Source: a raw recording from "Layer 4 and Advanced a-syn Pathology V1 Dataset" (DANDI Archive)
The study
Alpha-synuclein preformed fibrils, which seed Lewy-like aggregates, were injected into mouse primary visual cortex (V1), and neuronal calcium was later imaged there in vivo. The collection follows layer 4 activity 3-6 months after injection and, in another mouse line, an advanced stage of pathology.

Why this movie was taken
It is one of many runs in that collection, not chosen for its content. Live Scnn1a-Cre:GCaMP8s mouse 1152, 6 months after injection; whether it received fibrils or was a control is not stated. Two-photon imaging of GCaMP8s, targeted mainly to layer 4 excitatory neurons; it brightens when they fire and does not label aggregates. The run is labelled DG, read as drifting gratings; stimulus times are not stored. Left: fluorescence at fixed contrast. Right: same field, dF/F above each pixel's 30th percentile in the clip, 0% (black) to +97% (white), so decreases are not shown; fine speckle is noise and embossed edges are motion. Raw frames 273-872 of 1500 (10 per s), 4 averaged per movie frame: 150 frames, 0.4 s apart, 0-59.6 s on the clip's own clock. Frames were rigidly aligned and smoothed. Scale not recorded; orientation may be rotated or mirrored.

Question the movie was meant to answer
Which cells in this field change their calcium signal during the run, when, and are any changes shared between cells?

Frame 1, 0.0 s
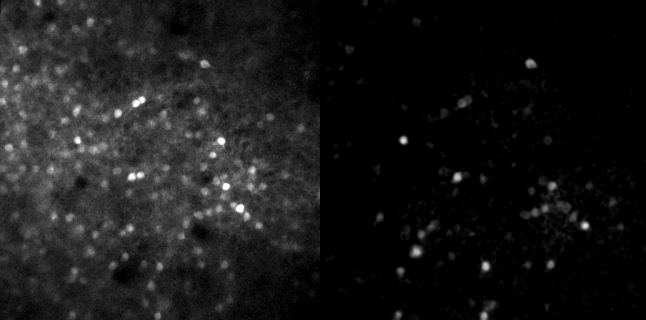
The field is a population of layer 4 excitatory neurons in the visual cortex of a living mouse. These cells receive visual input from the thalamus and from each other, and pass it mainly to layers 2/3. When one fires, voltage-gated channels let calcium in and GCaMP8s brightens; it rises quickly and fades over some hundreds of milliseconds, so each 0.4 s frame blends spikes from a short burst. In mouse V1 generally, orientation-tuned neurons with different preferences are intermixed, so a grating should recruit a scattered subset. This run asks which cells respond and whether they do so together; whether this animal carries synuclein seeds is not stated, and aggregates would not show.

At this moment activity is sparse. Many somata sit in a haze of labelled neurites and out-of-focus cells, with dark, unlabelled gaps that are probably blood vessels, but only one or two dozen stand clearly above their own baseline. Several of the strongest are far apart, while a looser group is weakly elevated together. Some of the brightest somata show little dF/F, so brightness also reflects expression or resting calcium. One adjacent pair is modestly raised in both members, one with a dimmer centre, as expected if GCaMP stays out of the nucleus. One frame cannot tell rising from decaying calcium.

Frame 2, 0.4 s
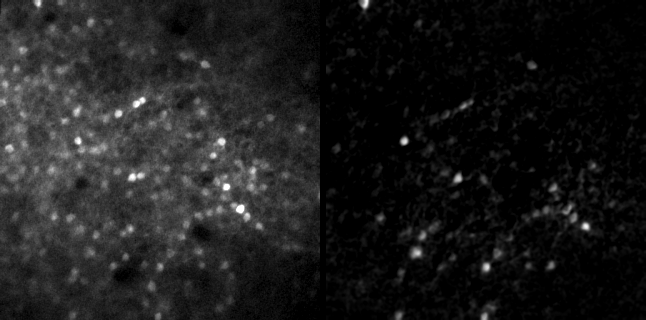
Individual neurons are going separate ways, not switching together. The soma near the upper edge of the dense region loses most of its elevation within one frame, the fall expected when a neuron stops firing and calcium is pumped out and buffered. Meanwhile a cell at the extreme top border brightens strongly in both fluorescence and dF/F, probably a new burst, although a small tissue shift could have brought more of it into view. One soma near the lower middle also rises modestly.

Several of the scattered strong cells remain about as high as before. With an indicator that fades over hundreds of milliseconds, that suggests continued spiking or large, slowly clearing calcium loads. The looser group stays weakly raised, with some members fading. The adjacent pair now appears as a thin streak along one edge, as do parts of that group, so motion makes their small changes unreliable.

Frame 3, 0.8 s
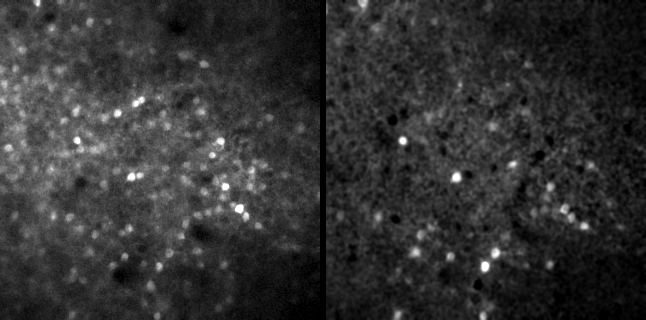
Calcium now rises in the labelled neuropil, the mesh of dendrites and axons between the somata, across much of the field within one frame. The dF/F background lifts broadly, and the raw haze brightens most in the densely labelled area. Shared input, such as a grating onset or a change in arousal, could drive many neurites together; axial tissue movement could also raise the haze, and no stimulus times can decide.

The somata do not follow uniformly. Two already active neurons climb further, as do two neighbours in the lower field, and a few others newly appear. Yet several clearly labelled somata remain as dark holes, at or below their own baseline, including the close neighbour of one strongly active cell. So the common rise coexists with selective firing, as expected if neurons receiving similar input differ in tuning or threshold.

The streak along the earlier adjacent pair has gone, supporting motion rather than firing there.

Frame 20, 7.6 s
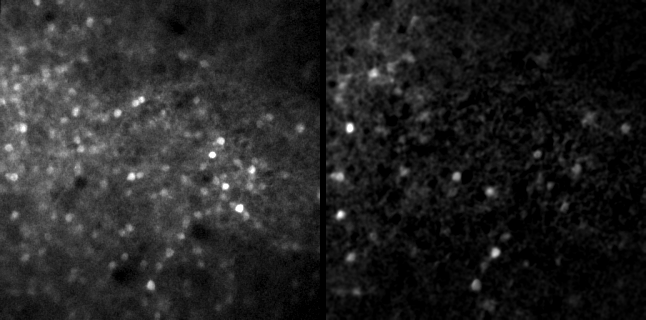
The shared neuropil activity proves transient and uneven, while somata take turns. The neurites stay raised for about 5 s, most strongly at 2.0-2.4 s with a bright central patch, then sink to a few percent above baseline over the right and lower field by 6.4 s, leaving the densely labelled upper left elevated. Drive shifting between local networks, perhaps as a stimulus changes, could explain this. A slow tilt or axial drift remains possible, since embossed edges appear as the signal falls.

Somatic timing differs by cell. One neuron in the cluster, already raised, peaks near 2.0 s and is back to its earlier level by 3.2 s, a brief burst. Two neighbours near the lower right edge peak together around 4 s and then fall. A cell low on the left edge switches on at 2.4 s and stays elevated for about 5 s. Two more sources then join it along that edge: an upper left-edge neuron climbs to the top of the dF/F range at 6.0 s and holds there, and a close pair between the two jumps at 6.4 s. Of the lower active pair, one fades early; the other dips and rises again by 7.6 s. A nearby soma that was a dark hole at 0.8 s is clearly active by 6.4 s, so silence there was temporary.

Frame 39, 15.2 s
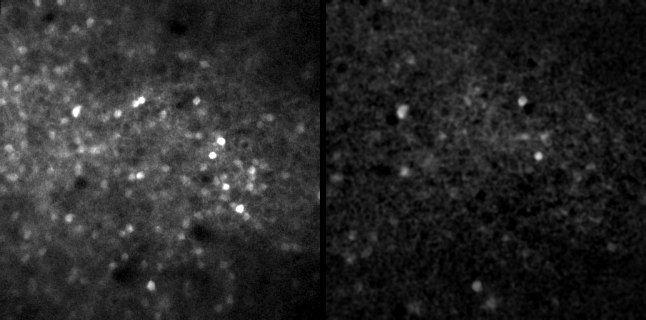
The active set turns over largely while the shared neuropil signal goes quiet and then returns in weak pulses. The raised neurites at the upper left fade by about 10 s, and most of the field sits near baseline until 11.6 s; a brief field-wide rise of about 8% passes at 12.0-12.4 s. A few somata stay active through the lull, so their calcium does not depend on the field-wide signal. The upper left-edge neuron that came on at 6 s stays very bright until 11.2 s, weakens by 12.8 s and is nearly gone at 14.0 s. That is too long for indicator decay after one burst and suggests sustained or repeated firing.

Others fire in turn: the left-edge pair flares again at 12.4 s and falls to about a third by 14.0 s, one clustered neuron climbs from about 9 s, peaks at 13.6 s and remains well raised, an upper-left cell switches on by 14.0 s, and another above the cluster by 15.2 s.

The neuropil lifts weakly near 14.0 s and again, to about 8%, at 15.2 s, with few somata joining. Shared input reaching selective neurons would fit. Dark rims beside the two newest cells suggest some tissue shift, but both also brighten in raw fluorescence.

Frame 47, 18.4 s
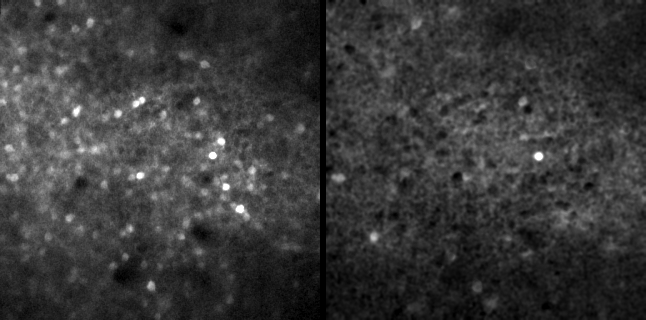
One clustered neuron goes into sustained activity while its neighbours fire briefly, so its calcium load is its own rather than the network's. Its soma peaked at 13.6 s, dips only partly by 14.8 s, is back at the top of the dF/F range by 16.0 s and holds there through 18.4 s, which implies continued or repeated spiking. Two somata just above it brighten together at 15.6 s and fade by 17.2 s, perhaps through shared input. The upper-left neuron stays high for about 2 s, then declines as its firing wanes, though it remains modestly raised. A lower-left cell switches on by 18.0 s.

The weak neuropil rise ebbs to about 3% by 17.2 s, leaving these cells bright against a quiet field, then a stronger, broad one builds to about 18% by 18.4 s. Shared drive is plausible. Dark-bright edges show a slight sideways shift, but the left member of a central soma pair, now a dark hole in dF/F, keeps its raw brightness while its surroundings and its partner brighten. It is probably silent rather than displaced out of focus. In layer 2/3 of mouse V1, neuropil modulation is likewise coherent over large distances and only weakly passed on to single cells (PMC5519560).

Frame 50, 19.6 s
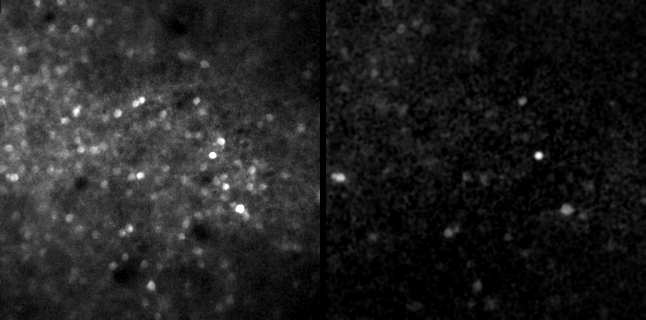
The field-wide signal collapses while selected neurons stay active or switch on, so their calcium again separates from the shared one. The neuropil stays raised through 18.8 s, falls by about 40% by 19.2 s and is down to about 4% by 19.6 s. The left member of the central soma pair hardly changes in raw brightness as its dark dF/F hole fills, so the hole came mainly from brighter surroundings, which favours real shared activity over tissue leaving the focal plane. In mouse V1, locomotion and arousal can move tissue and raise activity together, and a slight sideways shift does occur here.

The left-edge pair, which also flared at 6.4, 12.4 and about 16 s, jumps sharply by 18.8 s and remains bright, a recurrent response. An upper neuron that fired at 15.6 s peaks again at 18.8 s and fades, as after a brief burst, while a lower-right soma and a lower central one stand out by 19.2 s and persist. The sustained clustered neuron stays intense, so its firing probably continues; the lower-left cell declines.

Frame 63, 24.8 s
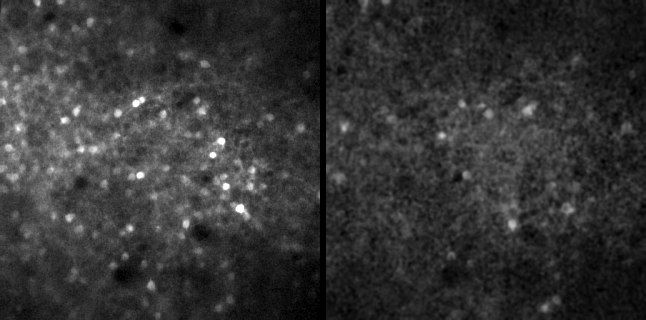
A scattered group of neurons now fires nearly together, the clearest shared somatic event so far. After a lull, two central somata switch on by 23.2 s against a quiet field. By 24.0 s several upper-central cells, one beside the lower dark gap and a pair near the bottom join them. The neuropil is only moderately raised then, drops to about 2% at 24.4 s while these somata stay high, and jumps to about 15% at 24.8 s, most strongly centrally, when some upper cells are already fading. Here somata lead the stronger shared signal, so recurrent local activity may feed it; a common input, such as a grating they prefer, could recruit them too. The dark spot beside the central soma is probably its silent neighbour seen against brighter surroundings.

By contrast, a broad neuropil rise at 22.4 s recruits few somata and is gone by 22.8 s. The sustained clustered neuron falls to about half by 20.8 s, holds near that level until 22.4 s and approaches baseline only by 24.4 s, far slower than indicator decay alone, so its firing probably tapers in steps. The left-edge pair is down to about a third by 21.2 s and fades by 22.0 s.

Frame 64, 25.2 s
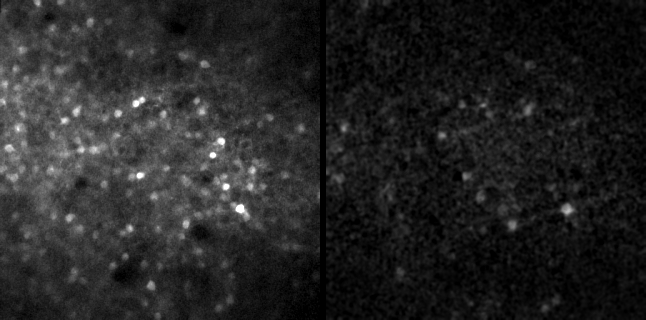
The shared event breaks up: the neuropil signal falls by about 60% within one frame, while the recruited somata fade more gradually and one clustered neuron strengthens. Upper-central cells, the cell beside the lower dark gap and the central soma remain above the background. Most are weaker, consistent with firing that is ending and calcium being cleared. The bright soma at the lower end of the cluster, raised at 24.8 s, instead climbs further, probably with a fresh burst. A fainter soma between the central cell and the dark gap also emerges, its dimmer centre fitting calcium signal in cytoplasm around a nucleus.

So fast a field-wide fall fits input that stops abruptly, since this indicator can halve in about 0.2 s once activity ends (fly neurons, PMC10060165); tissue moving back is the alternative. The dark spot beside the central soma persists, as expected of a cell that stays silent. Faint streaks near the cluster show slight movement, making the smallest changes uncertain.

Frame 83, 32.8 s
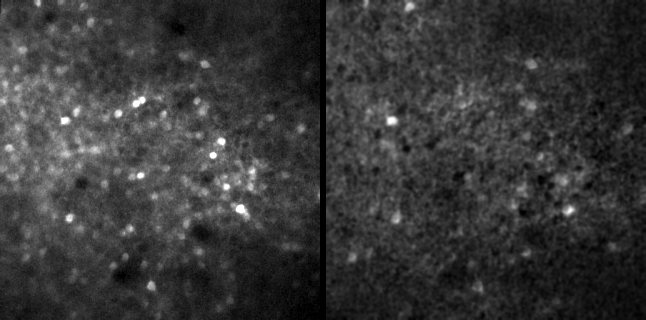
Two shared neuropil rises, about 4 s apart, recruit largely different neurons, but the first calls back part of an earlier group. Around 28.8 s the neurites brighten most in the central and right part of the field. Two upper-central somata peak with them, and the cell beside the lower dark gap and others of the group that fired near 24 s rise again too: about half of that group returns after dimming near 26 s. An upper-left cell also switches on. By 30.0 s the neuropil is quiet. By 32.8 s a broader rise includes the densely labelled left side. There a soma that was near baseline at 31.6 s brightens sharply in raw fluorescence too, probably a fresh burst, as does a cell at the top edge. A repeated stimulus or a loose ensemble could explain the return, and a changing stimulus the switch.

The central soma follows its own course, climbing from 26.4 s and peaking near 29 s. It dips to about half at 30.0 s and rebounds by 30.8 s in a quiet field, which indicates renewed firing, then declines and is only modestly above the haze at 32.8 s. The lower clustered neuron fades by 28.8 s and returns by 32.8 s. Small dark spots at 32.8 s are probably silent somata.

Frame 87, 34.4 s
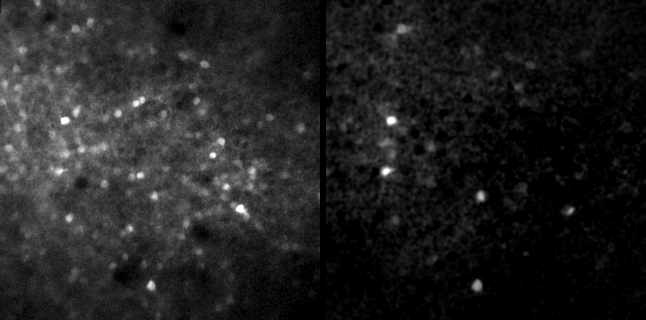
Neurons switch on one after another while the shared neuropil signal drains away, so their firing outlasts or starts after the common drive. The bottom cell jumps at 33.2 s, with the neuropil still high, and stays bright. A soma below the center first shows at 33.6 s and climbs through 34.4 s. A neuron at the left strengthens from 34.0 s, and an upper-left cell stands out only at 34.4 s; both also brighten in raw fluorescence. Recurrent excitation or a new stimulus phase could recruit such a sequence.

The left-side neuron that fired by 32.8 s stays near the top of the range, which probably needs continued spiking. Two upper-central neighbors rise together at 33.2 s and largely fade by 34.4 s, a brief shared response.

The neuropil weakens by 34.0 s and falls almost to baseline across the right and lower field by 34.4 s, but lingers at the upper left. That unevenness fits local networks quieting at different times, although tissue tilt could mimic it.

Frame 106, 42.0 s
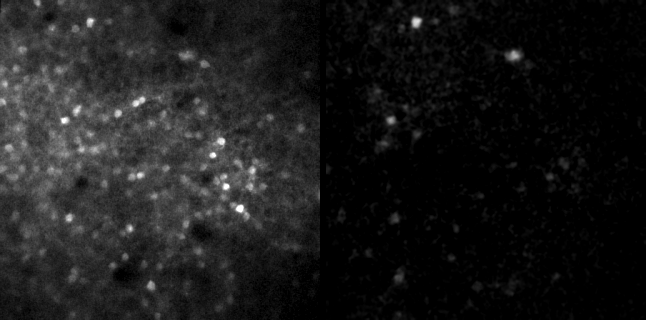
The network passes through its longest lull so far, then a new shared rise recruits a different set of neurons. Neuropil activity lingers on the left at 35.6 s but is near baseline everywhere by 36.8 s and stays there through 39.6 s. The two strong left-side neurons remain intense at 36.8 s in this quiet field, so their firing probably outlasts the common drive. Both are dim by 38.4 s, with a faint remnant at 39.6 s; the bottom cell and the one below the center fade over the same period.

At 40.0 s the neuropil rises broadly within one frame, and by 40.8 s only the upper of the two left-side neurons has fired again. Their earlier overlap therefore did not reflect obligatory coupling. A top-left neuron, neighbor of the cell active at 34.4 s, and an upper-central soma switch on too. By 42.0 s the neuropil has largely subsided and the left neuron has weakened to about half, but the upper-central cell holds its level. A new stimulus phase could explain this selection. The dark holes at 40.8 s are mostly somata that did not brighten with their surroundings; embossing shows a slight shift as well.

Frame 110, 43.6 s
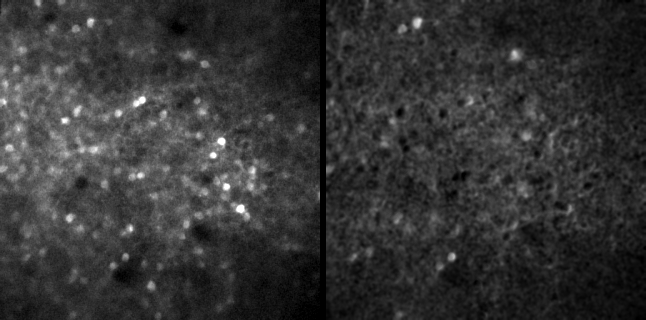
A handful of neurons fire asynchronously in a quiet field before the shared signal returns abruptly, so their activity starts without it. The top-left neuron decays to about a third of the dF/F range by 43.2 s, while its left neighbor, faint at first, begins to strengthen. This is the cell active at 34.4 s, so the two now overlap. The upper-central soma weakens as its right-hand neighbor brightens at 42.8 s, a brief staggered pairing. The soma beside the lower dark gap peaks then too, and the cell above the bottom gap brightens by 43.6 s.

At 43.6 s dF/F rises within one frame across nearly the whole field, even in sparsely labelled areas, and few new somata join. The top-left and upper-central neurons, however, rebound by far more than the haze, so cells that were recently active may be driven again by the same input. Shared input or arousal could drive the neurites. Several labelled somata, including the central pair, become dark holes with embossing around them. They keep their raw brightness while the surroundings rise, so they are probably silent cells, with a slight sideways shift, rather than tissue leaving the focal plane.

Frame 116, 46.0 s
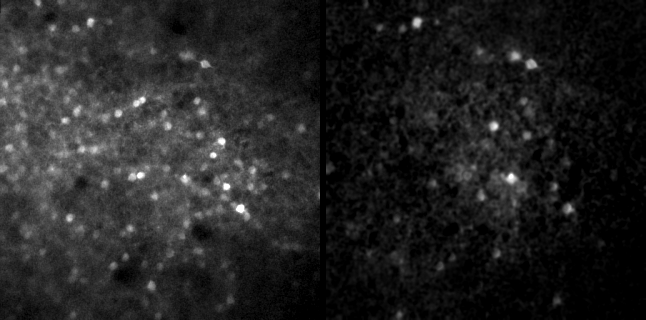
The shared signal stays up for about 2 s, then contracts to a central patch as a new set of neurons fires there. The neuropil fluctuates from 44.0 s, remains broad through 45.6 s and is gone from most of the field by 46.0 s. The right member of the central pair brightens by about a fifth in raw fluorescence at 45.6 s and stays raised, probably modest activity of its own. The central haze persists to 46.0 s and probably includes real local dendritic and axonal activity.

One central soma brightens abruptly at 46.0 s, in raw fluorescence too, as another above it, already rising at 45.6 s, climbs further; the lower clustered neuron also strengthens. This fits shared local drive or recurrent excitation.

Neighbours overlap without matching time courses. The two somata above the once sustained clustered neuron, which brightened together at 15.6 s, do so again at 44.0-44.8 s, a repeated pairing. Two cells beside the sustained top-left neuron peak around 44.4-44.8 s and fade while it stays bright. In the upper-central pair, the right-hand cell now rises while its partner is still active.

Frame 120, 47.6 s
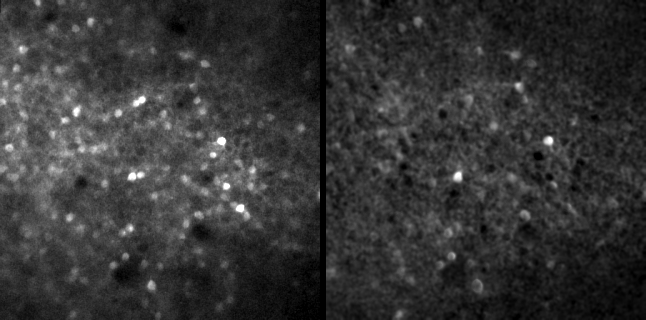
The neurons active in the central patch wind down as two others take over, before the shared neuropil signal returns. The central haze vanishes by 46.4 s and the field is quiet through 46.8 s. The two central somata that had been firing fade over about 1.5 s, as do the top-left neuron, the upper-central pair and the lower clustered cell, probably because spiking ends and calcium is cleared.

The upper clustered neuron is faint at 46.4 s, clearly raised at 46.8 s in the quiet field, and intense from 47.2 s. In the central soma pair the right member stays modestly raised, as it has since 45.6 s, whereas the left one is weak at 46.8 s and climbs sharply by 47.2 s, so touching neighbours keep separate courses.

Neuropil then builds broadly from 47.2 to 47.6 s. Shared drive could follow these cells or recruit them. The few dark holes, including the clustered neuron's close neighbour, are probably silent cells against brighter surroundings, and ring-like outlines suggest a slight shift. The left pair member's rise began before most of the haze.

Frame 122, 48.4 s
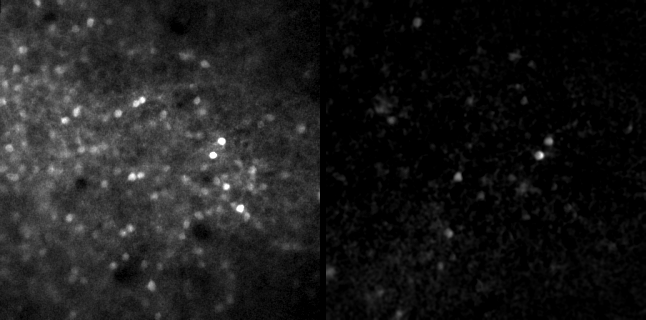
The shared neuropil signal drains away in under a second, and firing passes between two neighbours in the cluster. The upper clustered neuron and the left member of the central pair both weaken from 48.0 s but remain visible at 48.4 s, as expected if their bursts are ending and calcium is being cleared. The close neighbour, a dark hole at 47.6 s, is already partly raised at 48.0 s, about 20% above its baseline while the haze is falling, and becomes the brightest cell in dF/F by 48.4 s. A fresh burst starting near 48.0 s fits best. Staggered recurrent drive or different tuning could separate the two cells' timing.

An upper-left soma stays modestly raised at 48.4 s as the haze around it clears, and one member of the lower pair stays raised. The neuropil is then near baseline almost everywhere, with weak remnants at the upper left and lower left, so these somatic signals are not simply common haze.

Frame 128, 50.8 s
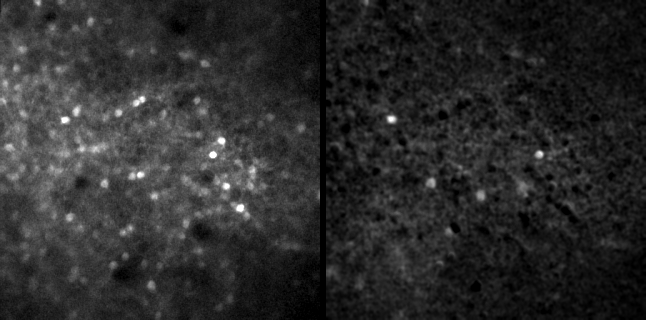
A single left-side neuron builds into sustained firing while the cluster's activity runs down, so prolonged activity again belongs to individual cells. This is the upper of the two left-side neurons that were intense from 34 to 37 s. Its soma, modestly raised at 48.4 s, climbs stepwise to about 50.0 s and stays bright through 50.8 s, in raw fluorescence too; a rise this long suggests accumulating bursts. A diffuse glow beside it is present before the climb and fades by 50.4 s, perhaps active local dendrites or an out-of-focus cell. The lower of the two clustered neighbours peaks near 49.2 s and then declines, while the upper one and the left member of the central pair fade, probably as spiking ends and calcium clears.

A weak neuropil rise, mainly on the left, passes between 49.6 and 50.4 s. At 50.8 s a much broader one appears within one frame with many soma-sized dark holes, one beside the still raised lower-pair member. These somata hold their raw brightness as the surroundings rise, so most are probably just silent, though the tissue also shifts slightly. Two central somata brighten in that same frame, probably by firing. One is the cell below the center that overlapped with this left-side neuron at 34-37 s.

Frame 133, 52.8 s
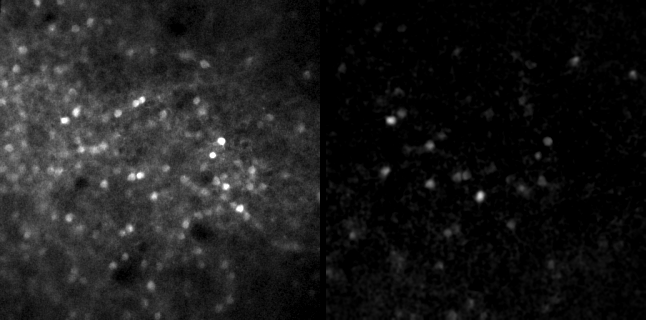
A staggered group of central and left-side neurons fires as the shared neuropil signal collapses, and their calcium clears more slowly. The two central somata seen at 50.8 s are truly active: the cell below the center jumps to near the top of the range at 51.2 s, and both stay raised after the haze leaves most of the field by 51.6 s. A soma above them emerges at 51.2 s and peaks near 51.6 s, when the lower of the two left-side neurons also switches on. With the upper one still firing, the three cells that were bright together at 34-37 s are active together again. Shared stimulus preference or membership of one ensemble could explain it, although their starts differ by seconds.

The sustained left-side neuron stays intense and only begins to weaken by 52.8 s, whereas its upper-right neighbour rises briefly around 52.0 s, again separating neighbours in time. The dark hole in the lower pair fills at 51.2 s while the haze persists, so the two are not tightly linked. By 52.8 s most of the group is fading in a quiet field, as both members of the central pair rise weakly and two distant upper-right cells emerge.

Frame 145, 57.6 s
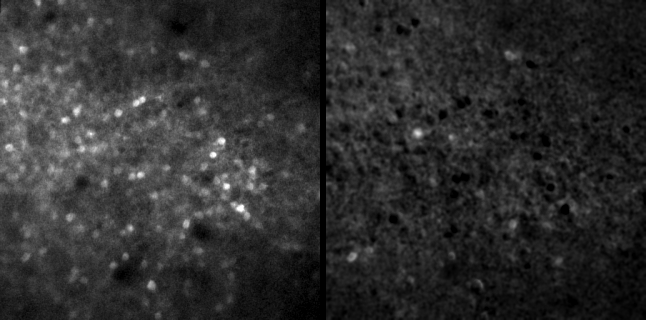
The active group winds down into a lull as deep as any in the clip, and the shared signal then returns abruptly with very few new somata. A moderate neuropil rise, strongest on the left, passes at 53.6 s while the earlier active neurons continue to fade. The sustained left-side neuron is weak by 54.4 s and barely raised at 55.2 s, probably because its firing ends and calcium is cleared. At 55.2 s almost the whole field is at baseline. A soma beside the bottom gap is already rising then, peaks by 56.0 s along with a right-hand clustered cell, and both fade by 56.8 s, so small bursts arise without broad drive.

At 57.6 s the haze lifts nearly everywhere, yet many somata, including both members of the central pair, stand out as dark holes. Their raw brightness does not fall; they simply fail to match the rise around them. Shared neurite activity with most cells silent, perhaps with arousal, therefore fits better than tissue leaving the focal plane, though a slight sideways shift accompanies it. One upper-left soma and one at the lower left brighten well beyond the haze, in raw fluorescence too, probably by firing.

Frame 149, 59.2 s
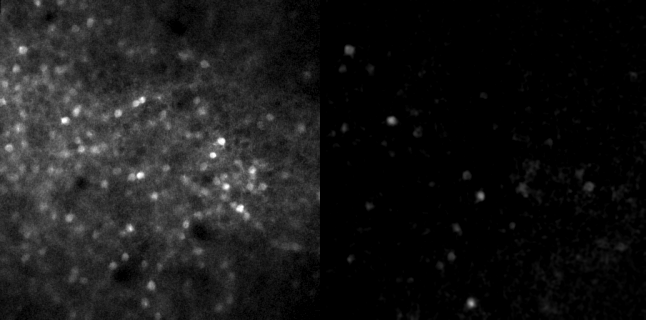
As the shared signal drains away, a new scattered set of neurons fires, and their calcium outlasts it. The haze weakens from 58.0 s and almost vanishes by 59.2 s, leaving a faint patch around the right-hand cluster. The dark somata, including the central pair, mostly refill by 58.8 s as their surroundings dim.

The central soma below the pair, the same below-center cell that fired at 34 and 51 s, rises from 58.0 s, before the haze clears, and two cells lower down, one beside the bottom gap, join it by 58.4 s; common input or recurrent excitation could link them. The upper of the earlier left-side neurons switches on at 58.4 s and peaks with it at 58.8 s, so these two distant cells overlap for a third time. The left-side neuron stays raised at 59.2 s, while its lower-right neighbour, the upper-left soma that flared at 57.6 s, fades. At 59.2 s a cell near the bottom border and a top-left soma stand out against the quiet field, so their rises are probably fresh bursts.

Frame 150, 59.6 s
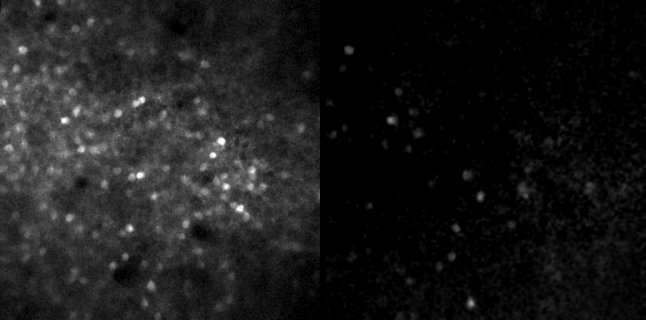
The left-side neuron and the central soma below the pair, past their peaks, keep winding down. Each loses a further tenth or so of its dF/F in this step but stays above baseline, a slow fall that leaves room for some continued spiking as calcium is cleared. The top-left soma and the cell near the bottom border, which had only just switched on, dip by less than a tenth, and the right-hand clustered cell is unchanged. A few left-side somata around the left-side neuron rise faintly. They may be starting to fire, but one frame at this amplitude cannot establish that.

A weak, speckled rise spreads over the sparsely labelled right side with little raw brightening. Noise over a dim baseline or slight tissue shift could explain it as well as neuropil activity.

Across the clip, individual layer 4 neurons fire in changing, partly overlapping sets, while the shared signal comes and goes, probably reflecting mostly neurites and out-of-focus cells with a small motion contribution. Without stimulus times or known fibril status, neither tuning nor pathology can be inferred.

